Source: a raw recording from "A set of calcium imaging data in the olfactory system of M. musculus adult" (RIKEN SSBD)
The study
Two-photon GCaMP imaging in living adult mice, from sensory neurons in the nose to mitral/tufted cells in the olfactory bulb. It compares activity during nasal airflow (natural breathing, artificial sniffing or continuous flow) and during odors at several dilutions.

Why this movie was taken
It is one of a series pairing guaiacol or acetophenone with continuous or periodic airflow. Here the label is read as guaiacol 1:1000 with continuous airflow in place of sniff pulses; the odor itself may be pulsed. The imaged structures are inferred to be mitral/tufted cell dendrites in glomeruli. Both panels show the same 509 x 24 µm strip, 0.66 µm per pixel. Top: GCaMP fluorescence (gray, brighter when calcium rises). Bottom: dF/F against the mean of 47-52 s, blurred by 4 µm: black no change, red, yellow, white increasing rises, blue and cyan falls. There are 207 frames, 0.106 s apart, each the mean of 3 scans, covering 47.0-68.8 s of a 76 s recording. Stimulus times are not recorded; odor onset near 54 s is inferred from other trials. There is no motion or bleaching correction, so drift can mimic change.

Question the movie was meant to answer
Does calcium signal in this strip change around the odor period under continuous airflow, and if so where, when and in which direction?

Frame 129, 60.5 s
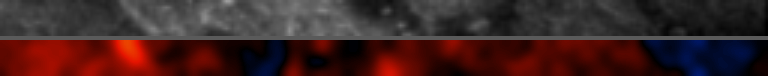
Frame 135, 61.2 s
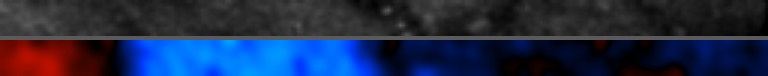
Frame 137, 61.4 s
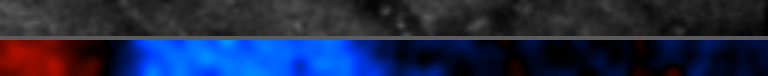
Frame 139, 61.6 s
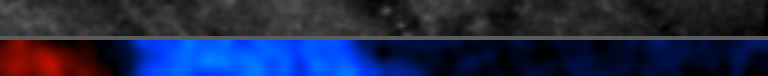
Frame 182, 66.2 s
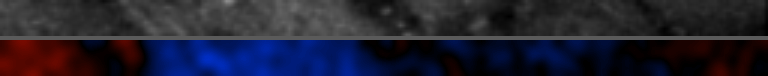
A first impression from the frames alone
Tufts driven hardest by the odor lose about a third of their resting fluorescence afterwards, enough to nearly erase the patch. Seen: right after the tenth burst the patch passes through rest (60.5-60.7 s) and reaches about 32% below it by 61.1-61.2 s. In the raw image it almost merges with its neighbours. It recovers quickly to about 14% below by 64.0 s, then very slowly, and is still about 9% below at 68.8 s. Inference: much of what looks like indicator expression at rest may be ongoing calcium from spontaneous or airflow-driven input, so a bright glomerulus here may be a tonically active one. The fast and slow recovery phases could be two processes, for example fading GABAergic inhibition and slower receptor or terminal recovery. Acid quenching of GCaMP after intense activity, or vessel dilation, are non-calcium alternatives.

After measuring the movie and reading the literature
Bright glomerulus almost fades out after odor
Right after a train of odor bursts ends, one brightly glowing input unit of the mouse smell centre drops far below its resting brightness in 6 of 6 movies, and in both movies with artificial sniffs it briefly answers air pulses only weakly while one neighbour keeps responding, so part of its resting glow is probably ongoing activity rather than dye alone.

What could not be tested comes first: there is no calcium-insensitive marker, no airflow-off trial and no view of the sensory terminals, so cause is inferred, and everything concerns one glomerulus in one field, probably one animal.

When the tenth odor burst ends, the brightest glomerulus does not simply return to rest. It reaches a minimum at 61.2 s, 32% below its pre-odor level, or just over half once the display's black level is removed. Its contrast with the tissue on its left falls from 2.7-fold to 1.35-fold. The dip occurs in 6 of 6 movies, with two odors and two airflow patterns, at 29-35%. Lateral drift is 0.05 pixel or less and the adjacent margin does not change. Averaging three scans and a 4 um blur cannot create it.

The two periodic-airflow movies test what the first reader inferred. Each artificial sniff makes this glomerulus flash before the odor. About a second after the last burst the flash is 34-42% of its size in both, although the right-hand glomerulus responds normally, so air was arriving. It returns to 71-72% one sniff later and 95-98% by 64.3-66.8 s. The floor is 0.120-0.123 gray units in all four guaiacol movies, below the normal trough between sniffs (0.18); it reads 0.16 in the two acetophenone movies, where the margin is brighter too. The likeliest reading is a brief loss of ongoing, airflow-driven or spontaneous calcium, so part of the resting brightness is activity. That fits published basal maps lowered by nostril plugging (PMC13116878).

Several measurements limit this. The early fall alone would also fit acid quenching over a steady background; only the later, modest lead of sniff size over mean brightness speaks against it, and with raw zero that lead is about two standard errors. The patch was already drifting down before the odor in the main movie, which may supply more than half of the late deficit, and nearly all of it in movie 146. So the slow phase is unproven; one exponential nearly suffices in 149. Depth does not follow odor drive across glomeruli: with acetophenone a neighbour responds more but dips less and later. The left glomerulus loses its sniff signal yet stays brighter.

The site is open. Reduced sensory drive is favoured by inference, because published M/T suppression usually accompanies reduced glutamate (PMC8059884); local inhibition and intrinsic hyperpolarization remain. The likely source paper (Iwata et al. 2017) could not be read and may plot this. What is left as new is the pairing of a deep post-odor dip with brief, local loss of the air response; its ingredients are known.

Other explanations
A. ACID QUENCH OF GCaMP as main cause, about 10%; some share of the tail about 25%. For: follows intense activity; with a background near 0.08-0.09 the early fall alone fits a multiplicative dimmer. Against: minimum within about 0.6-0.9 s of the last burst with half the lost sniff amplitude back about 0.6 s later, faster than pH recovery is expected to be (general knowledge, not tested); that same background predicts 0.80-0.81 sniff gain at 64.3-66.8 s, but 0.95-0.98 is seen.
B. VESSEL DILATION OR ABSORPTION, about 2%. Against: sharp onset and lateral edge, flat margin, sniff amplitude loss in the patch only relative to the right glomerulus.
C. MOTION OR FOCUS, about 1%. Against: shift <=0.05 px and same dip in 6 of 6. Axial movement was not measured directly.
D. MISSED OR WEAK AIR PULSE at odor-valve closure, about 3%. Against: normal right-hand sniff signal in 2 of 2. It cannot be tested in the four continuous movies.
E. BASELINE DRIFT OR BLEACHING, about 4% for the deep dip, but likely a substantial part of the tail after about 66 s. It cannot make a 50% fall and rapid rebound.
Sub-mechanisms if the best explanation is right, inference only: sensory-side loss of drive about 50%, bulb inhibition about 28%, M/T afterhyperpolarization about 22%.

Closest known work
Nearest: PMC13116878 (opened): basal calcium differs stably between glomeruli, is driven partly by endogenous and airflow-evoked receptor-neuron firing, and nostril plugging lowers it. Same: resting brightness contains ongoing, airflow-dependent activity. Differs: awake mice, ratiometric Twitch-2B, tens of minutes; no seconds-long post-odor dip in the passages read. Left as new: the dip after strong excitation and the brief loss of sniff response with it.
PMC8059884 (opened): suppressive M/T calcium responses usually accompany a fall of glutamate below baseline, attributed to reduced excitatory drive. Differs: window ends 0.5 s after odor; no undershoot after strong excitation found.
PMC4585128 (opened): after 30 s of odor, M/T glomerular odor responses are about 70% at 1 min with nerve-evoked responses intact. Differs: odor responses over minutes, not resting level.
PMC3610170 (opened): resting M/T fluorescence in the glomerular layer is higher awake than anesthetized, in line with spontaneous activity.
PMC6597857 (opened): visible GCaMP6f suppression depends on baseline activity and can follow clean-air inhalation.
PMC3578271 (opened): OFF and INHIBITED juxtaglomerular cells, attributed to the glomerular network; a counter-view to a sensory cause.
PMC8275716, PMC4672005, PMC6397952, PMC5719977, PMC4219419 (opened by keyword): no matching undershoot in the passages returned, and no match at all in the last two.

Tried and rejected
Lateral drift, saturation and global dimming: rejected. Missing air pulses: rejected in 2 of 2 periodic movies. Depth follows drive: within the patch it correlates with response (rho -0.37 to -0.80) but also, trivially for an absolute change, with baseline (-0.51 to -0.91), and it fails across glomeruli. Bi-exponential time constants: slow one unconstrained (200 s bound reached in 150). Early amplitude-against-mean mismatch as proof against quenching: withdrawn, explained by a background of 0.08-0.09. A tonic depression lasting more than 8 s: withdrawn as a firm claim, because of pre-odor drift.
PROCESSING: each frame averages 3 scans (0.106 s); the sniff rate of 1.67 Hz is below the sampling limit of about 4.7 Hz, so averaging can blunt but not create the loss. The 4 um blur can soften edges but not make a change across about 130 um. Gray and colour panels agree in time. Percentages depend on offset. The 47-68.8 s excerpt omits the earlier and last parts, so full recovery and longer drift could not be checked. The far-right area's large percentages come from a near-black baseline and were not interpreted.

